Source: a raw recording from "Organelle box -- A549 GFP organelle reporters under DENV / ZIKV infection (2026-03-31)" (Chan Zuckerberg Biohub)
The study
Live A549 human lung adenocarcinoma cells, each well carrying one GFP-tagged organelle marker (SEC61B, TOMM20, EEA1, PEX3, CLTA or RAB11A), were imaged in 3D every 6 h on a spinning-disk confocal, in two uninfected wells and in wells infected with Dengue or Zika virus. The collection allows organelles to be compared across these conditions.

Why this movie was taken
It is one field of an uninfected control, well B4, with no virus added. Left panel: GFP-tagged PEX3, a peroxisome marker, as a maximum projection that may not span the whole cell depth, gamma 0.7, fixed contrast, reduced in size; the brightest parts can saturate. Right panel: label-free phase of the same field, one plane, reconstructed from brightfield. 0.352 µm per pixel. There are only 4 frames, at 0, 6, 12 and 18 h after the first, so cells can move, divide or detach unseen between frames. No correction for bleaching, drift or focus was added. Fields of one well may overlap. Nobody chose this field for what it shows; it may be uneventful.

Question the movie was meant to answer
Without virus, do the number, brightness and distribution of PEX3-labelled spots, and the number, shape and arrangement of the cells, change over 18 h, and if so how?

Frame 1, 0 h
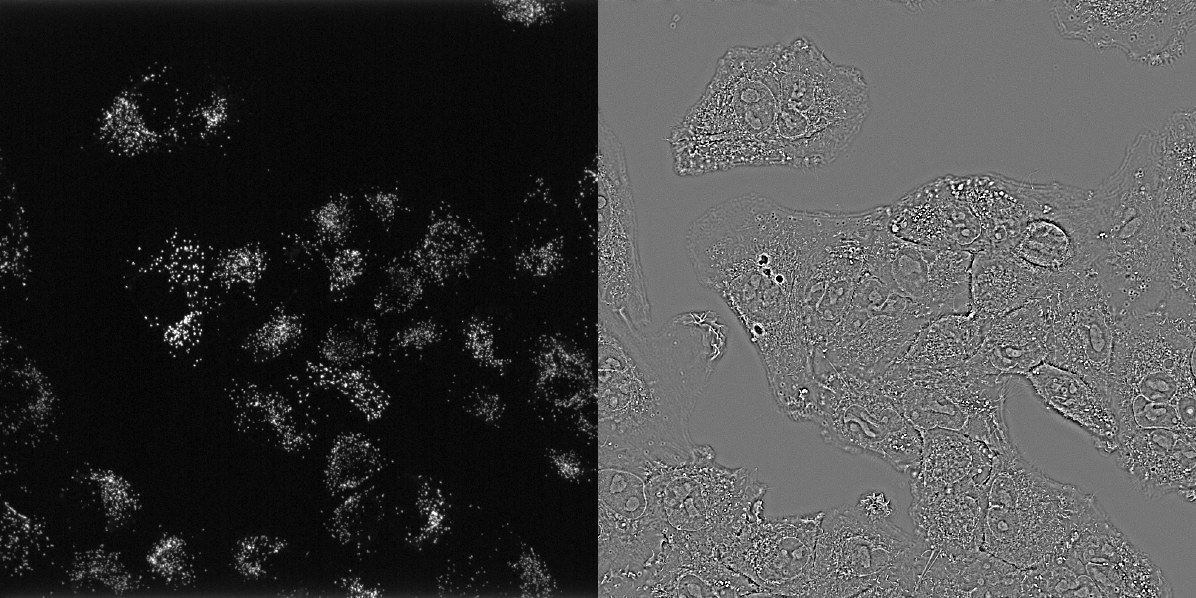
PEX3 sits in the peroxisome membrane, where it docks PEX19 carrying newly made membrane proteins, so each GFP spot should mark one peroxisome or a tight cluster. Peroxisomes shorten very-long-chain fatty acids, help make ether lipids and handle hydrogen peroxide. Cells balance their number through growth and division, new formation and pexophagy, while microtubules help distribute them. In other work, flavivirus capsid proteins bind PEX19 and peroxisomes are depleted, which may weaken antiviral signalling; but a Zika capsid mutant that cannot bind PEX19 still depletes them in A549 cells, so PEX19 capture may not be the cause (PMC8874546). This uninfected well asks how much the population varies without virus.

At the start, the A549 cells form spread, subconfluent epithelial islands, with nearly 30% of the substrate open and thin lamellae facing it. Nearly every cell holds many separate puncta with little diffuse signal, as expected if PEX3 is mostly membrane-inserted. Peroxisomes gather around or beside nuclei and thin out toward the lamellae, where the cytoplasm is shallow.

The cells already differ: a broad cell at the main island's free edge, containing several dense droplets or vacuoles, has sparser puncta about twice as bright as the field's median but no wider than the rest. That fits more PEX3-GFP per peroxisome or unresolved clusters; enlarged peroxisomes cannot be shown at this resolution. One rounded cell within the island shows neither the nuclear outline nor the nucleoli its neighbours have, and its puncta are scattered through the cell body. This favours mitosis over loss of adhesion, without a DNA marker to prove it.

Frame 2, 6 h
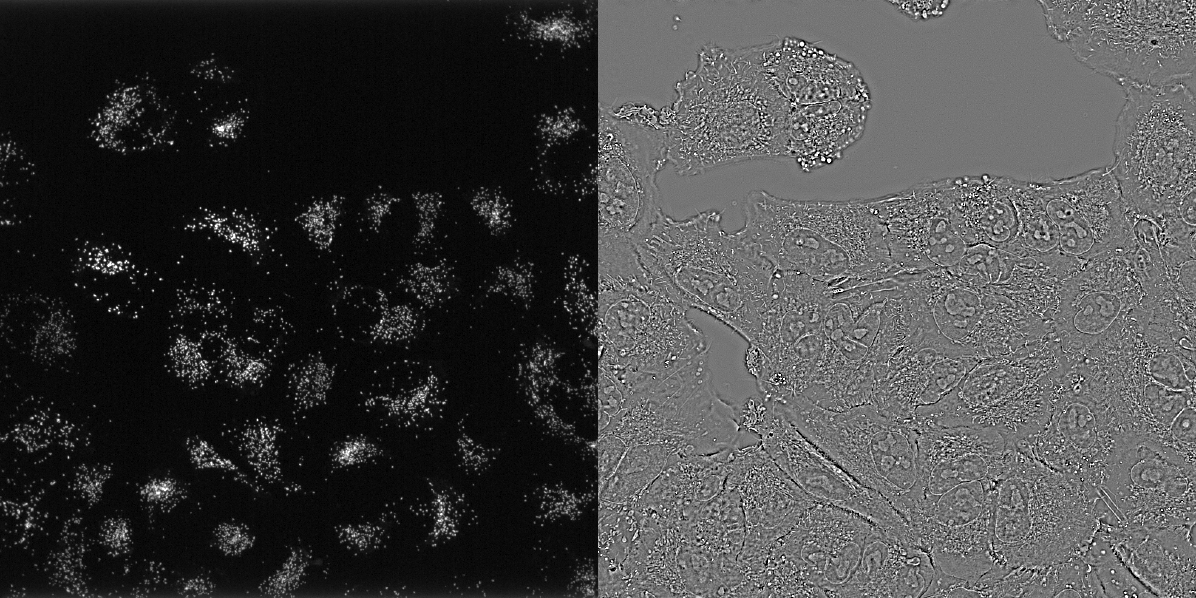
The epithelial islands are spreading and joining into a nearly continuous sheet. Open substrate has fallen by almost half, from nearly 30% to about 15% of the field. Cells have advanced into it, leaving only a narrow slit where a wide gap separated the left-hand cells from the main island, and the inlet on the island's other side has closed. The small upper island already touches its left neighbours. Actin-driven lamellae probably power this, with new cell contacts holding the joined edges.

PEX3 stays punctate in nearly every cell, with no general loss or diffuse release. Puncta have increased by about a fifth, in step with the area the cells now cover, so peroxisomes appear to be carried along as cells move, reshape and enter. The unusually bright puncta now occupy two neighbouring cells at the free edge, and the broad cell with dense droplets is no longer recognisable. Together the pair holds about as many bright puncta as that cell did, consistent with division sharing its peroxisomes between daughters, but migration could also explain this.

The rounded cell has gone from its place, where flat cells with closely spaced nuclei and separate PEX3 patches now lie; that favours completed mitosis over detachment without proving it. In the small upper island, two cells have become compact and granular, pressed together along a straight border, each with its own nucleus and PEX3 patch. They are perhaps retracting or re-spreading after a division; rounding itself is not seen.

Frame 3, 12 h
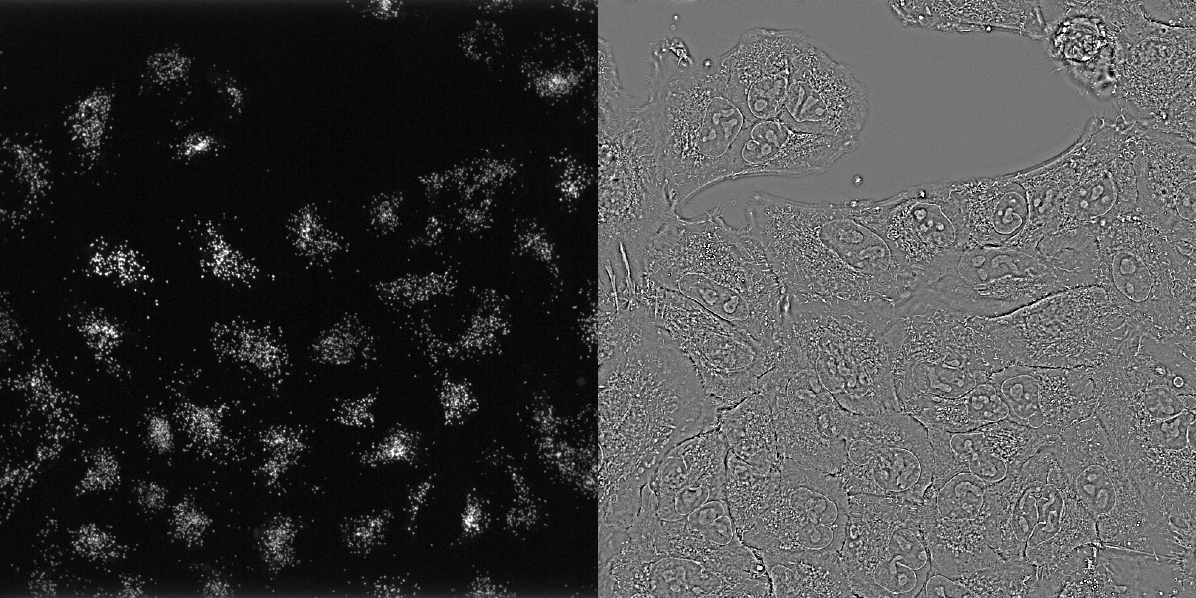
The A549 sheet is closing its remaining gaps, though more slowly, with about 11% of the field still open. The slit between the left-hand cells and the main island is now filled, and polygonal cells meet along sharper borders. The upper island's thin contact with its left neighbours has widened into a broad junction. Its lower edge and the main island's upper right edge form smooth concave arcs, which suggest actomyosin tension between anchored cells, while its lamella facing the gap stays convex.

In that island the two compact, granular cells have given way to flat cells, and four nuclei are now distinct, accompanied by several separate PEX3 patches. This argues against dying cells and fits re-spreading, perhaps after mitosis, although nuclei obscured at 6 h prevent a firm division count. Near the upper right, another cell has rounded up and looks granular. Its rather dim puncta form a ring around a clear centre and may be dimmer partly because of its height; mitosis and death both remain possible.

PEX3 remains punctate and mostly perinuclear. The two neighbours with bright puncta keep them, still about twice the field's median, so this looks like a cell-specific trait lasting at least 6 h, compatible with sisters. In the left one they have gathered more closely; in the other they have not. Across the field, puncta per covered area stay level. Uninfected cells thus rearrange extensively without obvious peroxisome loss.

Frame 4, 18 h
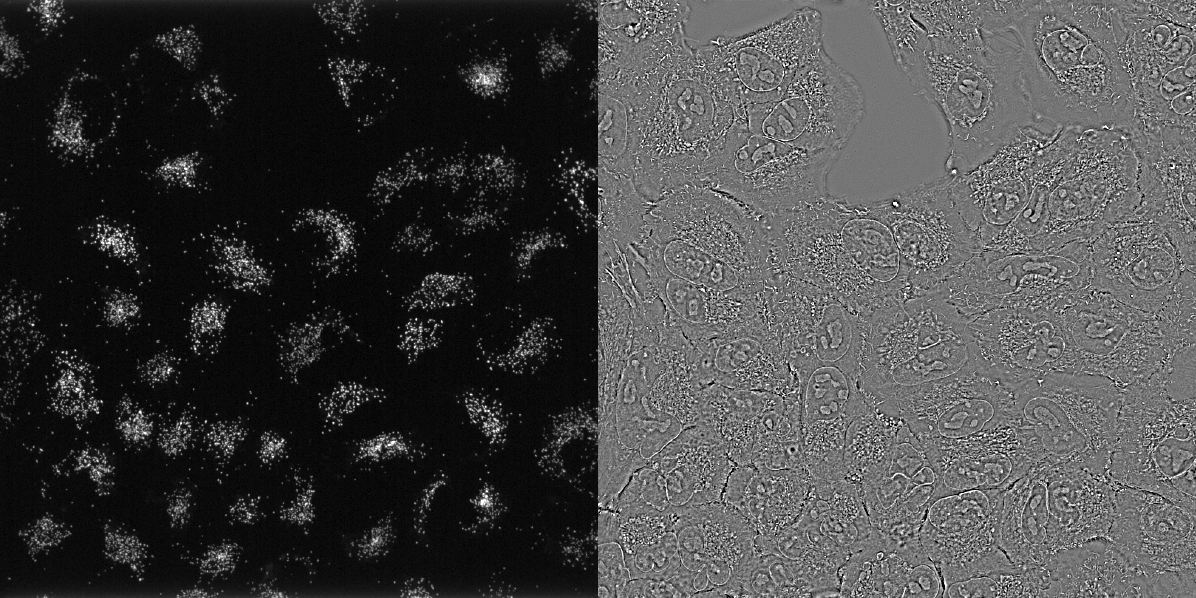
The A549 sheet has nearly closed and only about 4% of the field remains open. Flat cells from the upper right have spread into the space, leaving a smaller bay beside the upper island. The granular, rounded cell seen there at 12 h is gone. A flat, nucleated cell with a dense, bright PEX3 patch occupies its place; it resembles the 12 h neighbour more than the dim rounded cell, so that neighbour probably moved in. The rounded cell may have divided and re-spread nearby or detached; its fate is unresolved.

In the lower left, PEX3 clusters have rearranged into a more even pattern, including a row of four, but the area holds about as many clusters as at 12 h, roughly a dozen, and no more puncta. Migration or division could produce the row; neither is caught. Across the field, puncta rise only slightly and keep pace with the covered area, so peroxisomes do not become denser as the gap closes.

The two neighbours with bright puncta now diverge. The left one still holds puncta nearly twice as bright as the field's median, so the trait persists there. Its partner's puncta have become dimmer and more numerous, while its summed signal is little changed. Peroxisome fission or dispersal of unresolved clusters would fit; less PEX3-GFP per organelle, focus or a mistaken identity could also contribute, although the field's median brightness did not fall. Across the population PEX3 remains punctate, with no widespread loss: without virus, cells spread and rearrange, and cell-to-cell variation persists.

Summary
A549 cells keep their peroxisomes as separate organelles, while microtubules probably hold most of them near the nucleus. PEX3-GFP marks these membranes, so its pattern follows both the peroxisomes and the reshaping of the cells that carry them. At 0 h the cells form spread islands with nearly 30% of the field open, and peroxisomes crowd around or beside nuclei and thin out toward the lamellae. By 6 h the islands have advanced and largely joined, leaving a slit on the left and about 15% open. By 12 h that slit has closed and the upper island's thin contact with its neighbours has become a broad junction. By 18 h a nearly continuous sheet leaves one main bay at the top and about 4% open. The rounded cell at 0 h, without nuclear outline or nucleoli, is followed by flat cells with paired nuclei, which fits mitosis. Two compact cells at 6 h re-flatten; a rounded cell at 12 h has an unknown fate. No division was caught. PEX3 remains punctate throughout.

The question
The movie answers partly. Cell arrangement clearly changes: islands become a nearly closed sheet and cells become more polygonal. Cell number in the field appears to rise, with separate PEX3 clusters going from roughly 35 to 50, mostly by 6 h, through division, immigration or both. Detected puncta rise by about a third, matching the gain in covered area, so there are about 60 per 1000 µm² of cells at every time. Puncta brightness is steady, and their spread within clusters stays near 6.4 µm (median distance from centre), so PEX3 shows no general loss, diffuse release or compaction. True peroxisome number per cell remains unanswered: puncta overlap, the projection may miss depth, bright spots may saturate, and most cells cannot be tracked securely across 6 h.

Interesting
1. Peroxisome density per covered area holds steady while the sheet closes. Cells may make peroxisomes as they grow, or newcomers may bring their own. I am fairly sure of the trend, which one field of another uninfected well also shows, though a second field of this well rose. Frequent full-depth imaging with nuclei labelled would separate these. One-sided crescents of peroxisomes at 18 h are already present at 0 h, so they are not evidence of crowding.

2. Two neighbouring cells carry puncta about twice as bright as the field at 6 and 12 h, as one broad cell did at 0 h. By 18 h one is still bright and the other has dimmer, more numerous puncta. Sisters may share a high PEX3-GFP load, with fission or dispersal in one. I am moderately sure of the divergence, less of lineage. Frequent imaging with a second peroxisome marker and DRP1 inhibition would test it.

3. Smooth concave arcs coexist with lamellae along the open edges: concave stretches are present at 0 and 6 h, are most evident at 12 h, and convex lamellae still border the bay at 18 h. Closure may combine crawling with actomyosin tension. I am sure both edge shapes occur, less of their cause. Actin and myosin labels, laser cuts, and Arp2/3 or ROCK inhibition would tell.

